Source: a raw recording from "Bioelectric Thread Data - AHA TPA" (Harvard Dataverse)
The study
The authors make fibrin threads seeded with human iPSC-derived cardiomyocytes (WTC-GCaMP6f line), meant to carry excitation between pieces of heart tissue. Optical mapping was used to test them in culture and in a perfused rat heart.

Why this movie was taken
It is one of several repeated trials (paced at different rates, unpaced, or with the other tissue paced) on one preparation, so not an independent sample. Two linear engineered heart tissues (upright bars) are bridged by a thread (crossbar), day 2 of coupling; here the left tissue is stimulated at 1 Hz. Left panel: raw fluorescence, grey (voltage dye di-4-ANEPPS, per the data dictionary). Right panel: -dF/F, 0-5%, black-purple-orange-pale yellow; bright = depolarised. The trigger channel gives 8 pulses, at 0.29 s and then every 1.000 s; a pulse does not imply a response. 409 frames of 20 ms, each averaged from 1 ms frames, cover the whole recording, 0-8.18 s. Pixel size is unknown. Change is against a running 2 s resting baseline, lightly smoothed and damped in dim areas. Motion is not corrected, so flicker at edges can be movement, and glow beside tissue can be scattered light. Use of a contraction blocker is not recorded.

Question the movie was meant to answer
When the left tissue is paced, which parts of the preparation (either tissue or the thread) show voltage signals, when, and how do these relate to the stimuli?

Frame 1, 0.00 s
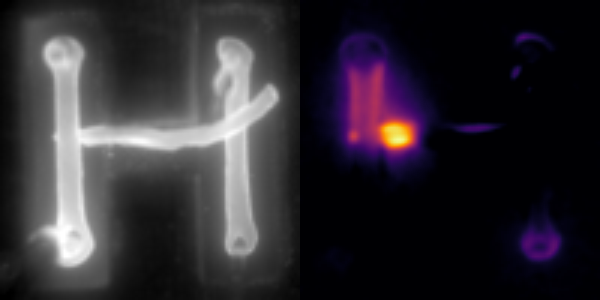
Two strips of engineered heart tissue lie side by side, each anchored at its ends and bridged by a fibrin thread seeded with human iPSC-derived cardiomyocytes. Normally an electrical stimulus opens sodium channels in nearby cardiomyocytes, and current passing through gap junctions brings neighbouring cells to threshold, so depolarisation spreads as a wave; calcium entry then sustains the plateau and triggers contraction. The experiment asks whether a wave started in the left tissue can enter the thread, cross it and excite the right tissue. That requires working junctions at both ends, which two days of contact may or may not have produced.

The preparation is not at rest even before the first recorded pulse at 0.29 s. The upper half of the left tissue carries a moderate di-4-ANEPPS signal, ending near the thread junction, and the thread's left end is brighter still, while the lower half of the left tissue stays dark. A beat is therefore in progress; a single frame cannot say whether it was spontaneous or paced before recording began, or which way it travelled. The brightest patch may also include movement of the thread's end. The body of the right tissue is dark, but its lower end carries a weak signal that could be the last of an earlier beat. The thin signals at its upper rim and along the mid-thread edge look more like motion.

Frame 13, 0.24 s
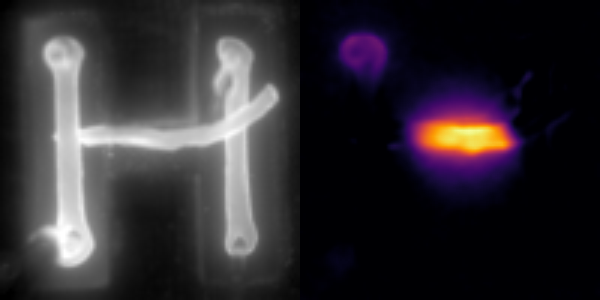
A full wave of excitation is now travelling along the thread from the left tissue toward the right, and it began before the first recorded pulse (0.29 s), so that pulse did not cause it. The di-4-ANEPPS front advances at a nearly steady pace over most of the gap in 0.24 s and stays strong. The thread's left end recovers behind it, losing its signal between about 0.12 and 0.20 s. A travelling front with an orderly recovering tail argues for regenerating action potentials passed between coupled cardiomyocytes rather than passive spread, and makes movement an unlikely explanation for the bright patch at 0.00 s.

In the left tissue, recovery sweeps upward from the thread junction, while the upper end brightens and then fades last. The beat therefore probably travelled up this strip and branched into the thread on passing; its dark lower half may have already repolarised. The weak signal at the right tissue's lower end is gone by about 0.12 s, as the tail of an earlier beat there would be. The new front is now near the right tissue, whose body remains dark, so transfer of this wave is still untested.

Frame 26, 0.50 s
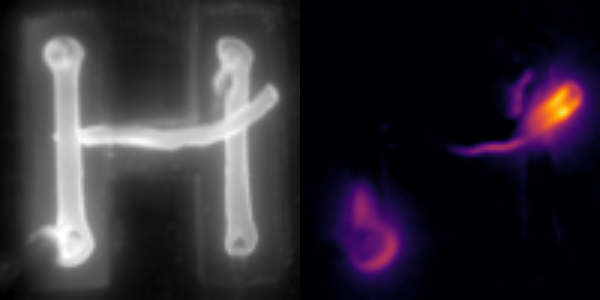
The thread's wave reaches the right tissue, passes over it and fills the thread's free end, but has barely begun to act on the tissue itself. The di-4-ANEPPS front keeps an even pace across the crossing at about 0.32 s and reaches the free end by about 0.46 s, while the thread behind it repolarises. The right tissue beside the contact stays nearly dark for most of this time and shows only a faint rise at 0.50 s. Almost 0.2 s of depolarisation in the overlying thread has thus not yet brought the strip to a full upstroke, as expected if few junctions carry the current or if the tissue is a large load. It is too early to call transfer a success or a failure. The tissue's side flap and the thin line left along the thread's lower edge could be movement, though late-recovering cells could explain the line.

Meanwhile a new depolarisation begins at the left tissue's lower end around 0.36 s, roughly 70 ms after the 0.29 s pulse, and strengthens and spreads slowly. This is probably the first paced response. Its origin supports upward travel of the previous beat, which might itself have followed a pulse before recording began.

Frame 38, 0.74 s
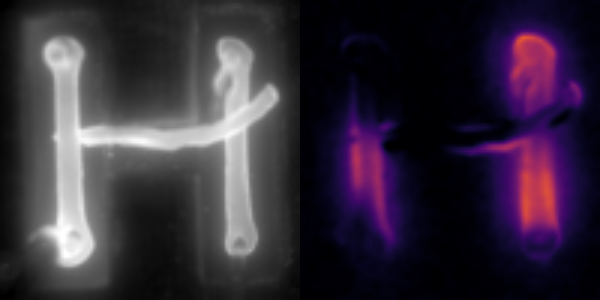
The right tissue now fires, and its wave starts at the thread. Depolarisation takes hold beside the crossing between 0.50 and 0.54 s, then runs both up and down the strip, reaching the upper end by about 0.70 s and nearing the lower end by 0.74 s. Outward spread from the contact while the thread itself repolarises argues against scattered light and makes an independent beat less likely. The tissue responds nearly 0.2 s after the thread's front reached it, far longer than travel across so short a distance needs. A few junctions from a thin thread probably had to charge a larger tissue before it reached threshold; in patterned heart-cell cultures, a narrow strand leading into a bulk of cells disperses its current, and this can delay or block the impulse (PMC4201087). This beat descends from the wave already under way before the 0.29 s pulse.

In the left tissue, the probable paced wave climbs to the thread junction by about 0.66–0.70 s while its lower end recovers. The thread shows no new travelling front yet; its edge lines and dark patches probably include movement.

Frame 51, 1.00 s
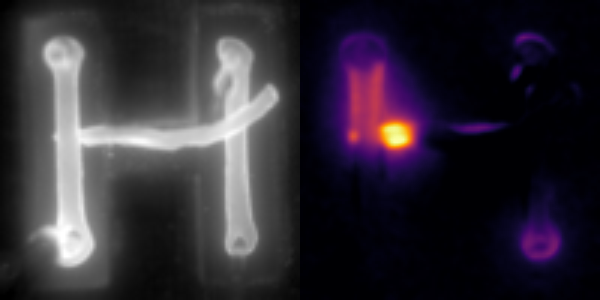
The paced wave now enters the thread. In the left tissue, depolarisation climbs past the junction toward the upper end while the strip below repolarises. The thread's left end shows a faint edge signal at first, then fires strongly from about 0.91 s at the strip's gap-facing side. From there excitation spreads both ways, into the gap by 1.00 s and back across the strip to the thread's cut stub by about 0.95 s. The thread thus fires roughly 0.2 s after the wave reached its level in the strip. A large tissue feeding a small thread should have current to spare, so this wait suggests that the junction itself is weakly coupled and that thread cells charge slowly before firing.

The right tissue recovers outward from the thread contact, its two ends last. That matches the order of activation and strengthens the case that the thread triggered this beat.

The pattern closely repeats that at 0.00 s, one pacing period earlier. The first beat was therefore probably paced by a pulse before recording. The persistent mid-thread edge line does not join the front, so movement remains likelier there.

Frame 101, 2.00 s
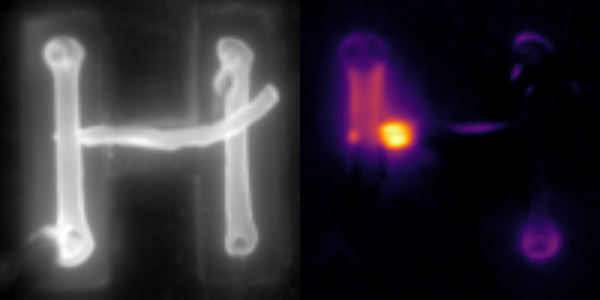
The preparation repeats its whole activation sequence with the pacing period, as expected if each pulse drives one beat in the left tissue, thread and right tissue. The wave attributed to the 0.29 s pulse crosses the thread, fills its free end by 1.50 s and excites the right tissue in both directions by 1.66 s. After the 1.29 s pulse, a new wave rises from the left tissue's lower end by 1.50 s, climbs past the junction and fires the thread's left end again by 2.00 s, matching 1.00 s closely.

The path from pulse to the right tissue's first response therefore takes about 1.2 s, longer than one period. Both tissues are depolarised at 1.66 s, but from successive pulses. Slow conduction and delays at both junctions are the likely cost, without a dropped beat so far. Spontaneous firing near 1 Hz is unlikely: the order and the origin at the thread repeat, and in separate unpaced recordings of this preparation beats came irregularly, about 1–4 s apart.

The thread's edge lines favour its lower side, then its upper side, consistent with contraction shifting it back and forth.

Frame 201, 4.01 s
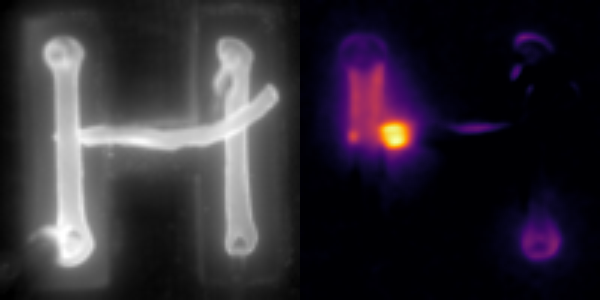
The preparation holds a stable one-to-one rhythm: each pulse is followed by one beat in the left tissue, one in the thread and one in the right tissue, with no beat dropped. At 4.01 s the di-4-ANEPPS pattern nearly overlays those at 2.00 and 3.01 s, and the cycle between follows the same order. The left tissue's lower end stays locked to the pulses within a few milliseconds, which spontaneous firing would not.

A path longer than one period does not block because each segment rests before it is needed again: the thread's left end is dark by 3.25 s and refires only at about 3.93 s. That rest allows every beat through, but recovery is probably incomplete. In an unpaced recording of this preparation, transfer into the thread took about 0.1 s longer for beats that followed the last by just under a second than for beats after pauses of several seconds. In another, with the other tissue paced at 1.5 Hz, entry into the thread took longer on each beat until one beat was dropped. Both contacts therefore probably deliver enough current for reliable transfer at 1 Hz, with limited reserve.

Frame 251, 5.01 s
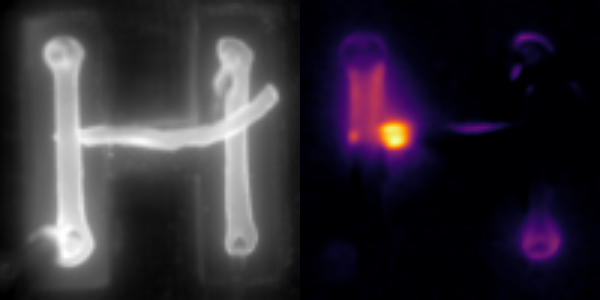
The preparation completes one more one-to-one cycle without visible change: the left tissue, thread and right tissue fire in their usual order. The state at 5.01 s again matches 4.01 s, so neither junction fails or shows a delay growing enough to see.

This cycle also shows where the long path spends its time. After the 4.29 s pulse, the left tissue's lower end is barely active at 4.35 s, and its front then climbs evenly until it is near the upper end at 5.01 s. The thread's front runs from the left junction at about 3.93 s to the crossing by about 4.33 s, some 1.4 times faster than the left strip's, and the right strip conducts almost as fast as the thread. The paced strip is therefore the slow conductor. The thread's crossing, about 0.4 s, is still the longest single leg because it is the longest stretch; the two contacts together cost about as much over almost no distance. Fewer gap junctions, poorer cell alignment or less sodium current could slow the left strip, and partial connexin-43 knockdown does slow iPSC-cardiomyocyte sheets (PMC10703822); voltage maps cannot separate them. The thread's stronger di-4-ANEPPS change need not mean larger action potentials, since dye loading and background differ.

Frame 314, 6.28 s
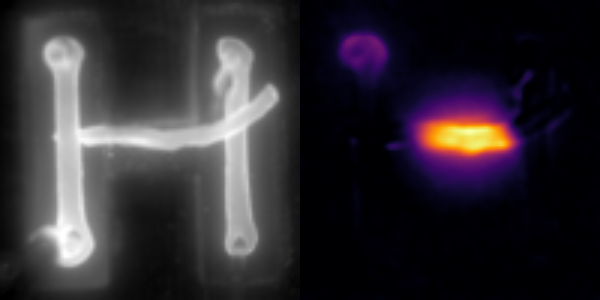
The preparation completes another one-to-one cycle in its usual order, and after the 5.29 s pulse a new wave again rises up the left tissue and re-enters the thread. The wave in the thread lies slightly further along at 6.28 s than at 5.21 s, as expected because 6.28 s falls about 70 ms later in the pacing cycle.

At 6.28 s the thread carries a self-contained wave. Its front nears the right tissue while its tail has already left the left junction, so the left tissue no longer sustains it. The thread's left end fires by 5.01 s and is dark by 5.21 s, so its action potentials are probably only a few hundred milliseconds long.

The late-firing right tissue could have re-excited the thread, but no front returns between 5.65 and 6.05 s. Thread cells near the contact were probably still refractory, or the return current was too weak. The persistent edge lines do not advance toward the left tissue.

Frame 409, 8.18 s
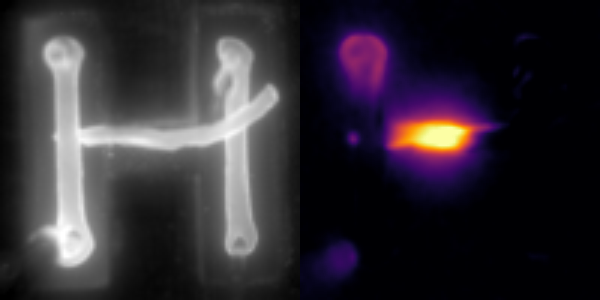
The preparation ends the recording still conducting one beat per pulse from the left tissue through the thread to the right tissue. At 8.18 s the upper left tissue is recovering while the thread carries its wave into the gap, almost exactly as at 7.18 s. Delay does build up, but very slowly: the left tissue's lower end still answers each pulse with the same latency as at the start, whereas the thread's left end now fires nearly 20 ms later after its pulse, and the right tissue about 25 ms later. The lag accumulates a few milliseconds per beat along the route rather than at one contact, which suggests slight adaptation of conduction to the pacing rate or a slow change in the tissue's condition, not an approaching block.

In between, the right tissue again stays largely dark at 7.56 s, then fires both ways from the contact by 7.68 s, while the next paced wave climbs the left tissue. The thread therefore relays excitation but does not synchronise the tissues. The last wave, from the 7.29 s pulse, is cut off before it reaches the right tissue.

A patch beside the left tissue's lower end builds up gradually from about 7.2 s without spreading or following the beat, so it is probably drift or movement rather than excitation.

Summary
The paced left tissue starts each beat at its lower end. Depolarisation climbs the strip, enters the thread, crosses it and then excites the right tissue, presumably cell to cell through gap junctions. The recording opens with one such beat in progress, probably from an earlier pulse, and with the right tissue's lower end finishing the beat before that. The front crosses the thread by about 0.32 s, fills the free end by 0.46 s and fires the right tissue from the contact at 0.50–0.54 s. The 0.29 s pulse is followed by left-tissue activity at 0.36 s and thread firing at about 0.92 s. This order recurs without a missed beat: the thread fires nine times one second apart, including the initial beat and the last near 8.1 s. Pulse to right tissue takes about 1.2 s, so successive beats overlap. That time lengthens by only about 25 ms over the recording, while the left tissue's own latency stays constant.

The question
The movie answers this clearly for sequence and rhythm. Both tissues and the whole thread show voltage signals, one beat per pulse. Left-tissue activity begins about 0.07 s after a pulse (0.36 s), the thread's left end fires at about 0.63 s (0.92 s), and the right tissue fires at about 1.2 s (1.51 s, repeated each second to 7.55 s). Right-tissue spread from the contact supports transfer through the thread. Separate recordings of this preparation strengthen this: unpaced, it beats irregularly, about 1–4 s apart, so the 1 Hz rhythm is driven by the pulses. Unpaced beats also cross the thread, at least once from right to left, and pacing the other tissue at 1 Hz drives one-to-one conduction the opposite way. Causation is still only partly settled: there is no cut-thread comparison, pulse assignment relies on tracing the wave, and the last pulse's beat is cut off before the right tissue.

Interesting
1. Both contacts delay excitation by nearly 0.2 s. A small strand feeding a larger mass is known to slow transfer (PMC4201087), which fits the right contact, but the left contact runs from large to small, so weak coupling is likelier there. The reserve looks limited: entry into the thread took about 0.1 s longer after short intervals than after long pauses in an unpaced recording, and at 1.5 Hz, with the other tissue paced, it lengthened beat by beat until one beat was dropped. Confidence is moderate, since overlap hides the contact. Step the rate at each end, repeat on later days, and stain connexin-43.

2. The thread conducts about 1.4 times faster than the paced left strip, and the right strip nearly matches the thread, so the left strip is the unusual one. Poorer alignment, fewer junctions or less sodium current could explain this. Confidence in the ranking is fairly high, in the cause low. Make calibrated activation maps and compare alignment, connexin-43 and sodium channels.

3. The thread's free end fires beyond the crossing and is still depolarised at 0.50 s, just as the right tissue starts to respond. It might prolong current into the contact, or merely add electrical load. Confidence that it fires is high, but any role is a guess. Trim the overhang and remeasure delay and the fastest rate transmitted, with a contraction blocker to remove the movement that probably produces the edge signals.

